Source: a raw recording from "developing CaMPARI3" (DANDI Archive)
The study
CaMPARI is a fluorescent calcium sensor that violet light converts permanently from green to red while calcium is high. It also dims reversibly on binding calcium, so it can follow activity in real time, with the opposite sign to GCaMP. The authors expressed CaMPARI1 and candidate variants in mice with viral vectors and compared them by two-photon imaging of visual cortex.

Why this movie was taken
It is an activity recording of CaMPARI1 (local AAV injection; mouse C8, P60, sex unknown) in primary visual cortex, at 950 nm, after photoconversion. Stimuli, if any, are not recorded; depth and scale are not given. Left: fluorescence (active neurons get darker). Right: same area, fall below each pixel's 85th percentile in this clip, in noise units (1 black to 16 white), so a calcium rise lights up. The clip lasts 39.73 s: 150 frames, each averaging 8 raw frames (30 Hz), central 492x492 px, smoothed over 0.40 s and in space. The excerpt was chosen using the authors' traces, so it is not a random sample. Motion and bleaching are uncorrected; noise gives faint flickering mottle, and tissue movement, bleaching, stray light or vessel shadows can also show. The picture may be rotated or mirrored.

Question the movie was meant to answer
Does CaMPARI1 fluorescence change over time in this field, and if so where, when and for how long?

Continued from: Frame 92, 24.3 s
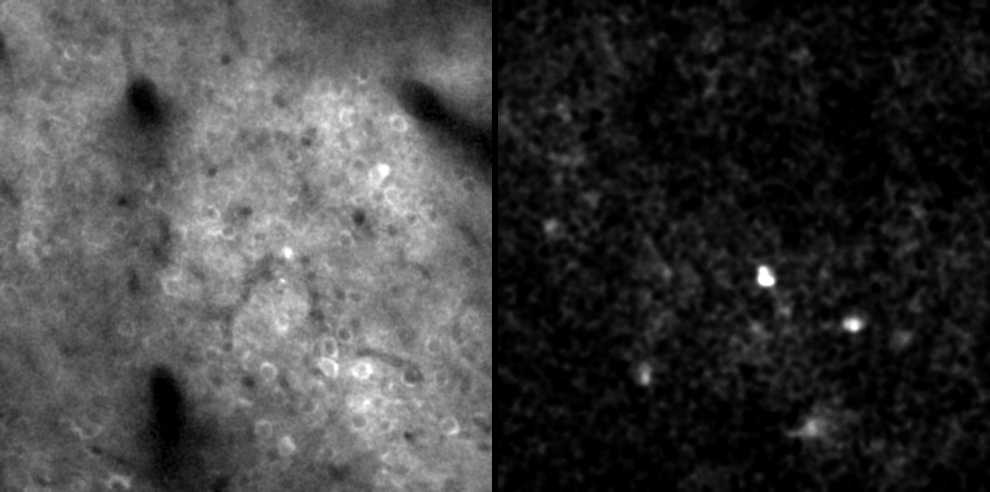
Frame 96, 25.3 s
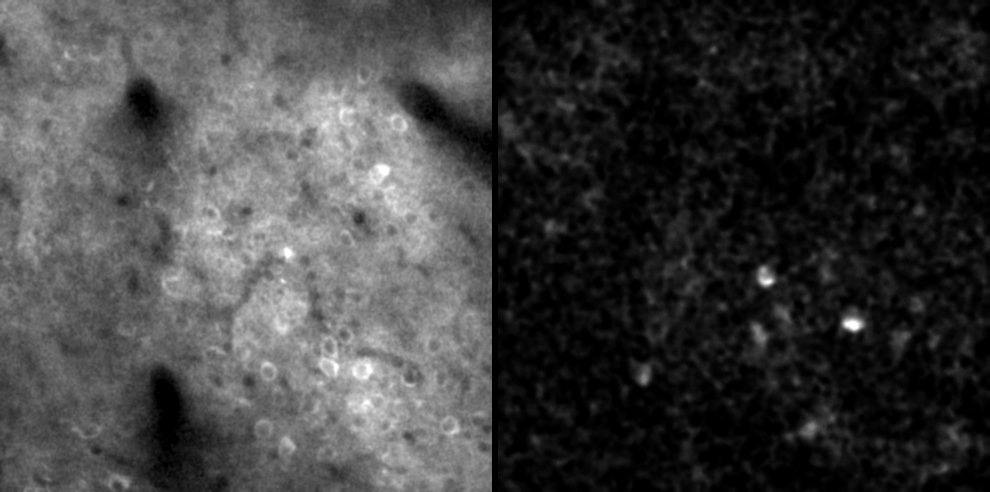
The small cell at the tip of the rounded neuropil patch is clearing its calcium. Its dimming map now drops below the display ceiling and shrinks to a crescent, as its fluorescence recovers from 19% below its bright level at 24.3 s to 11% at 25.3 s, half its greatest fall. Pumps and exchangers are probably outpacing entry, so CaMPARI1 sheds calcium and re-brightens. Rise, peak and decay at one place make a real calcium event well supported; the crescent fits cytoplasm around a nucleus.

The recurrent site near the ring-shaped cells meanwhile reaches its deepest, about 18% near 24.8-25.1 s. One cell recovering while another peaks argues against a field-wide brightness change and suggests that a shared start was followed by different firing. It looks flattened again, so its earlier rounding says little about whether it is a soma or process.

Inside the patch, two loose foci strengthen by 24.8-25.1 s and persist; local processes or small cells may be weakly active. The site between the brightly filled cell and the vessel, active at 11-14 s, also dims weakly again, by about 5%. The focus among the lower rings and the one beside the elongated vessel both weaken.

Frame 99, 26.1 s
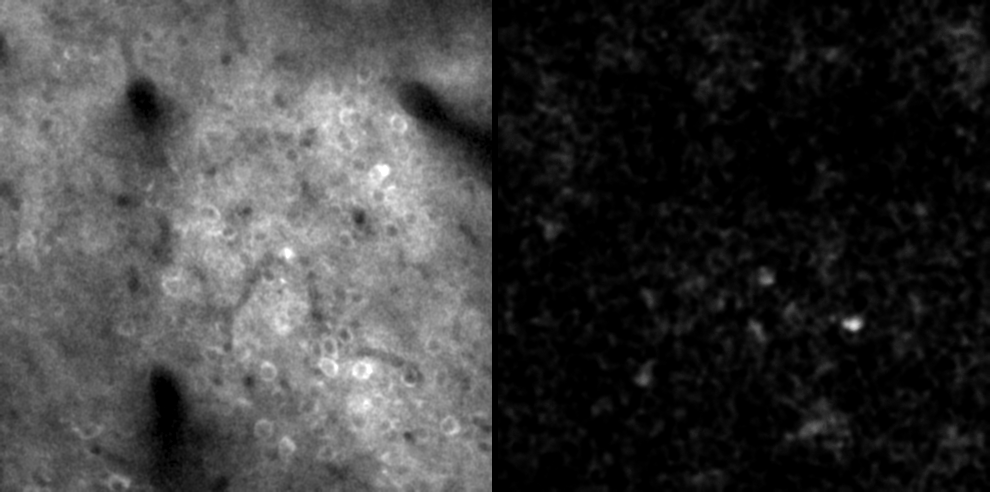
The small cell at the tip of the rounded neuropil patch continues to clear its calcium. Its crescent-shaped remnant weakens at each step from 25.3 s without a rebound, and by 26.1 s about a third of its greatest fall in fluorescence is left. This is the pace expected if firing has stopped, pumps and exchangers lower calcium, and the slow release of calcium from CaMPARI1, with a half-time near 2.4 s in purified protein [PMC6202339], stretches the recovery. The response has spent about 3 s below half depth, so a real calcium event is well supported.

The recurrent site near the ring-shaped cells stays the strongest in the field and has only just begun to recover, from about 17% to 15%. It peaked more than a second after the tip, so its later decline is expected even without more prolonged firing.

The two foci inside the patch weaken only slightly, and the one among the lower rings also eases, while mottle thins over much of the field. Overall contrast does not change, so a return in depth is unlikely; slight brightening may exaggerate the weakest recoveries, but the two strong sites recover relative to their surroundings as well.

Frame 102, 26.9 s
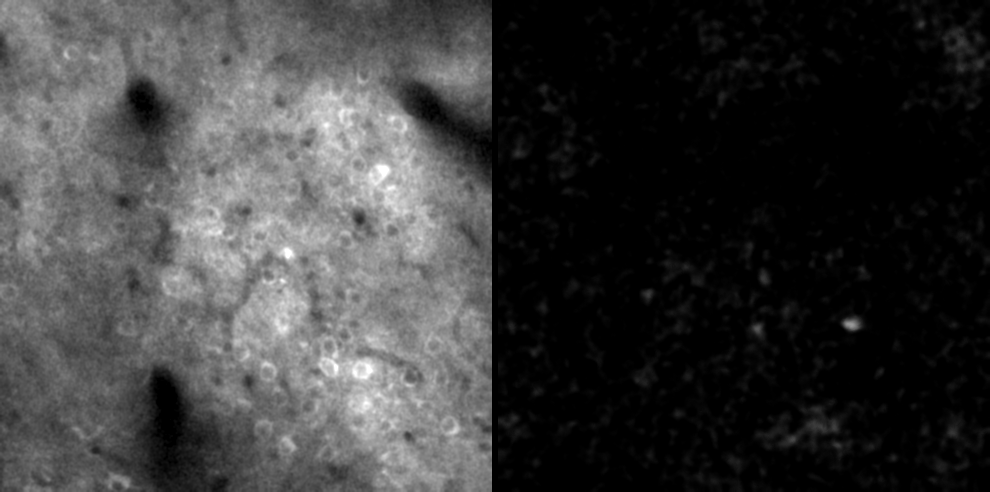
The small cell at the tip of the rounded neuropil patch approaches rest: less than a quarter of its greatest dimming remains by 26.9 s, and a small ring-shaped body looks more distinct there. Re-brightening cytoplasm around a dark nucleus fits calcium leaving CaMPARI1 and makes a soma more likely than a bare process.

The recurrent site near the ring-shaped cells is also clearing, from about 15% to 12% below its bright level, without moving, and remains the strongest in the field. It lags mainly because it peaked later. The tip cell took about 2 s to recover halfway, and the neuron near the large vessel about 1.6 s, so all these decays are close to the 2.4 s half-time with which purified CaMPARI1 releases calcium [PMC6202339]. Small differences among cells could still reflect tapering firing, calcium load or clearance, but the sensor probably dominates.

Mottle thins again across the field, as the tissue brightens by 1-2%. Both recoveries are much larger than that, so little of them is shared brightening. A diffuse patch over the bright neuropil below the rings also weakens but persists; weak shared input or drift could explain it.

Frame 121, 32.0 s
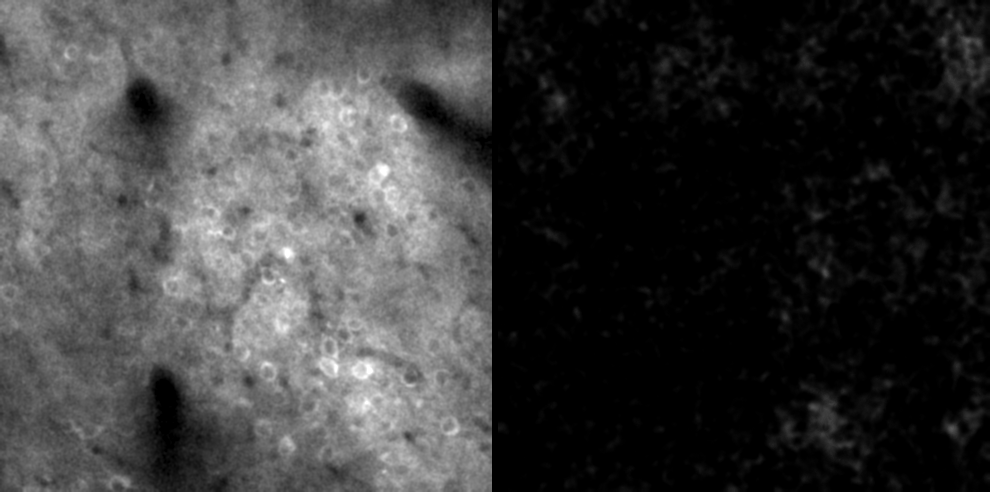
The recurrent site near the ring-shaped cells finishes clearing its calcium slowly. Its dimming map is almost empty by 28.5 s, but the fluorescence is still about 6% down then and reaches its bright level only near 30.7-30.9 s, without a rebound. It had fallen below half depth from 22.4 to 27.7 s, its longest event so far. Repeated firing probably sustained it, and slow release of calcium by CaMPARI1 adds a tail.

No strong event replaces it. A ring-shaped cell beside the large vessel dims by about 7% at 28.3 s and recovers by about 30.9 s. A ring near the field's edge, beyond the bright neuropil, also dims from about 29 s, is clearest near 30.7 s at about 8% and then weakens only in part. Both could be modest calcium rises; neither ring clearly vanishes, so they are less certain than the earlier events.

The neuropil below the rings keeps a loose, fluctuating dimming, while widespread mottle returns by 30.4 s and partly thins by 32.0 s. Weak shared input is possible, as is a slow change in illumination or blood absorption. The cells hold their position and contrast, so a depth shift is not needed to explain it.

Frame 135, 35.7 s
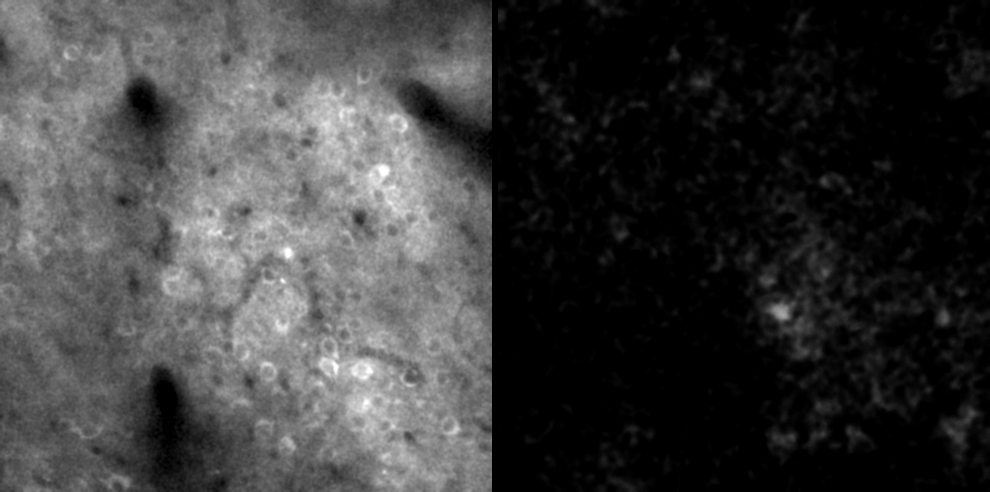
A cell or local patch of processes inside the rounded neuropil patch begins a calcium rise. Its focus is faint at 33.3-34.4 s, firms up by 35.2 s and is clearest at 35.7 s, about 8% below its bright level, without moving. It stayed visible at 34.4 s when mottle nearly vanished everywhere, so a field-wide brightness change alone cannot explain it. Weak dimming also spreads through the neuropil around it by 35.7 s, and the ring-shaped cell at the patch's tip starts to dim, by about 4%. Shared input to local cells, dendrites and axons would fit. The tissue shows no measurable shift, which weakens movement as the cause, but no decay has been seen yet.

A separate compact site beyond the brightly filled cell, the one that dimmed near 19.2 and 22.4 s, shows its strongest signal: barely present at 32.5 s, about 11% down at 33.3 s, fading at 34.4 s and a trace by 35.2 s. A brief burst in a small cell or process, followed by clearance, would fit, and recurrence at one place makes noise unlikely.

The loose dimming below the rings thins by 34.4 s and returns only weakly, leaving sustained activity there unproven.

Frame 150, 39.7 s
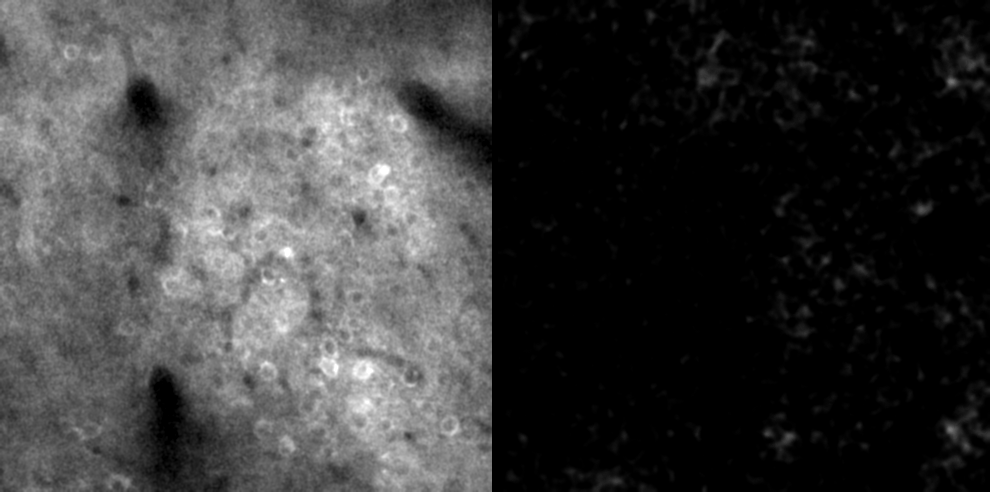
The recurrent site near the ring-shaped cells has a fourth calcium event. The compact focus above the thin dark vessel lies exactly where the previous three occurred: it is faint at 36.3 s, about 12% down at 37.1-37.3 s, still clear at 38.4 s and nearly gone by 39.7 s. The deepest points of its last three events, at 12.5, 24.8 and 37.1 s, are about 12.3 s apart, and the first was already under way at 0 s.

Other members of the earlier responses return with it. The ring-shaped cell at the patch's tip dims by about 7% at 36.5-37.1 s, and the site between the brightly filled cell and the vessel by about 7% from 37.6 s to nearly 39 s. The focus inside the patch, already rising, breaks up by 37.1 s and is gone by 37.9 s. Such repeated, near-coincident activity suggests a shared rhythmic drive, either a repeated stimulus or a slow cortical rhythm; the movie records neither.

Beyond the brightly filled cell another site rises from 37.9 s, peaks near 38.9 s and eases by the clip's end. The loose patch beside the ring near the field's edge persists without a clear peak, so drift remains possible there.

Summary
Cortical neurons fill their cytoplasm with CaMPARI1, so many somata look like rings. Firing admits calcium, which binds the sensor and dims it; pumps and exchangers then clear the calcium and fluorescence recovers. Activity was sparse, but partly coordinated.

One compact site near the ring-shaped cells was active four times: at the start (onset missed), then with deepest points at 12.5, 24.8 and 37.1 s, each a fall of about 12-18%. Other sites joined it. The small ring-shaped cell at the neuropil patch's tip dimmed near 11.2 s (7%), 23.7 s (22%) and 36.8 s (7%), and the site between the brightly filled cell and the vessel near 0.3, 11.7, 25 and 38 s (5-10%). Weaker foci beside the elongated vessel and in the patch followed. A soma near the large vessel (17.3-23.5 s, 16%) and a compact site beyond the brightly filled cell (19.2, 22.4 and 33.3 s) kept different times.

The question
Yes: CaMPARI1 fluorescence changes at a few compact, fixed sites, while most cells show no convincing event. Clear events spend about 2-5 s below half depth. Rings that vanish and return, local falls up to 22% and repetition favour calcium over bleaching. Cells shifted by less than a tenth of a pixel overall and kept their contrast, so movement explains little. Field-wide dimming of 3-4% could be weak neuropil calcium, illumination or blood absorption. Weak foci stay unresolved. The movie cannot give spike counts, stimulus responses or true kinetics, and its excerpt was selected for activity.

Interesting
1. The recurrent site's events came about 12.3 s apart, and about eight other compact sites followed its time course, far more than followed time-shifted copies of it. A clip from this dataset made during visual stimulation also cycles at about 12 s, and a published CaMPARI1 protocol used 4 s gratings with 4 or 8 s of gray [PMC9871923]. A repeated visual stimulus is therefore a good guess; a slow cortical rhythm, with correlations strengthened by anaesthesia [PMC4338011], is another. Recurrence: sure; cause: a guess. Test with logged stimuli and recordings in the dark.

2. The vessel neuron and the site beyond the filled cell were active mostly between those shared events. They may prefer other stimuli or belong to another group. Low confidence, since the vessel neuron fired once. Test over many cycles.

3. Strong events recovered halfway in about 1.5-3 s, close to the 2.4 s expected from CaMPARI1's calcium release rate of 0.29 per second in purified protein [PMC6202339]. The sensor probably limits the visible decay, so long events need not mean long firing. Fairly sure. Test with cell-attached spike recording during imaging.

